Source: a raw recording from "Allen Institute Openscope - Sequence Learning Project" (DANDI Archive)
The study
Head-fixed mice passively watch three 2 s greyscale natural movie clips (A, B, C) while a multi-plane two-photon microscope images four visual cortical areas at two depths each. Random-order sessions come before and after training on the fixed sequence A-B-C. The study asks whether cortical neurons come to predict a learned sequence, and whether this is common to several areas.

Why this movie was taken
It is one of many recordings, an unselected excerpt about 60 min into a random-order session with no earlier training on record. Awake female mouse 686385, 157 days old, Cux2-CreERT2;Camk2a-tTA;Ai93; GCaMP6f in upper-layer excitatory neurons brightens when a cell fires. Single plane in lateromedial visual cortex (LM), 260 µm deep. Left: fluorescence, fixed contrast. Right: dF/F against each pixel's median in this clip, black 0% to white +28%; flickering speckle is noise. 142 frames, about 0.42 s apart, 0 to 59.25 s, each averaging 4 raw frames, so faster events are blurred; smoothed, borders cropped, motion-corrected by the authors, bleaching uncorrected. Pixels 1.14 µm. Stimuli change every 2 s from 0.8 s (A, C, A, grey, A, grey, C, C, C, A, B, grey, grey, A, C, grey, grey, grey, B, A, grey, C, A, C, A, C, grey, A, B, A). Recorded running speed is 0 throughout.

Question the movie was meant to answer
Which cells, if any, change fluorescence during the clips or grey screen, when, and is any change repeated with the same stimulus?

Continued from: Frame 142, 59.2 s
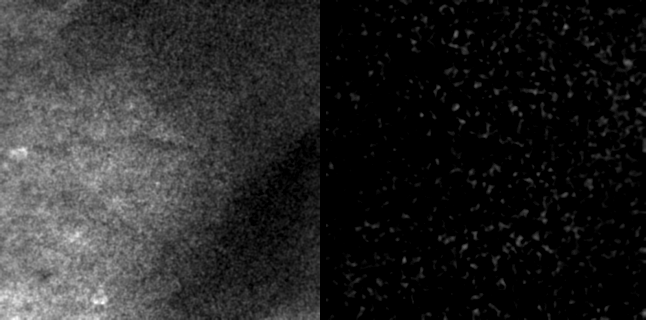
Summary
In this patch of LM, spikes in upper-layer excitatory neurons let calcium in, GCaMP6f brightens, and the signal falls within about a second as calcium is cleared. At any moment most somata show no signal, while roughly twenty sites fire brief bursts at scattered times. Several cells fired almost together at the end of one A (6.7 to 7.1 s), including a mid-field soma that fired again at the end of the next A (10.9 s). Other bursts came in B (a dim-region soma at 21.4 s, the small soma between the bright pair and the ring cell at 38.2 to 38.7 s) and in grey (somata beside the vessel shadow at 24.0 to 25.6 and 34.0 to 36.1 s, a far-margin cell at 34.5 to 36.1 s, a mid-field soma at 54.2 s). The bright pair proved to be one neuron, with strong bursts at 22.7, 52.1 and 55.0 s; the last two clearly lit its dendrites. The ring cell never fired visibly. Neuropil swung by a few percent, with one jump of nearly 7% at 56.7 s. The ring cell's image stayed constant in most frames, so depth shifts do not explain the main events. Silence here does not mean no spikes: in such mice most one- and two-spike events go undetected in simulated large-field imaging (PMC8060029).

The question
Partly. Many cells clearly change fluorescence, but bursts began about as often in grey (0.87 per s) as in clips (0.94 per s), so much of the firing is probably spontaneous. Neuropil averaged about 1% higher in clips than in grey, a small difference unlikely from shuffled stimulus labels (p about 0.01). Best repeats: the bright-pair neuron was raised 1.0 to 1.4 s into five of nine C clips (0.0, 4.2, 29.8, 44.1, 52.1 s), but also in A and B; no clear rise of it began in grey. Neuropil rose 0.5 to 0.9 s into four of eight C clips (3.4, 29.4, 43.3 to 43.7, 51.3 to 51.7 s), with the small soma in two of them. A soma near the ring cell fired 0.5 to 0.6 s into two of ten A clips (19.3, 45.4 s), and a far-margin cell rose early in three (9.2, 27.3, 55.0 s). Each failed in other presentations, including all three consecutive C clips for the pair and the neuropil. These phases were picked after seeing the data; across all clips and phases the pair's C preference does not survive shuffling. No cell was shown to respond reliably, and three B clips are too few to judge.

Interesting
1. The bright-pair neuron's dendrites lit with its soma at 52.1 and 55.0 s, as expected if spikes spread back into them. The joint rise is fairly certain. The branches faded first, but the soma was saturated at its peak, so faster dendritic clearance is unproven. Unsaturated, faster imaging would test it.

2. One soma beside the vessel shadow fired for about one frame at 8.8, 16.8, 26.9 and 36.6 s, each time within roughly 0.2 s of a stimulus switch, to A, C, A and B. A response to abrupt change is possible, but it stayed silent at most switches and chance is plausible. Aligning its whole-session activity to every switch would test it.

3. The field-wide jump at 56.7 s was nearly proportional everywhere, even in the vessel shadow, and three quarters was gone in one frame. A synchronous volley fits GCaMP6f decay times; movement in depth is also possible, because the ring cell looked least like itself then. Brief epileptiform events were seen in one of seven mice of this genotype (PMC5604087), but they recur often and this happened once in the clip. Confidence is low. Unaveraged frames, the other simultaneously imaged planes, and pupil and face video would help.

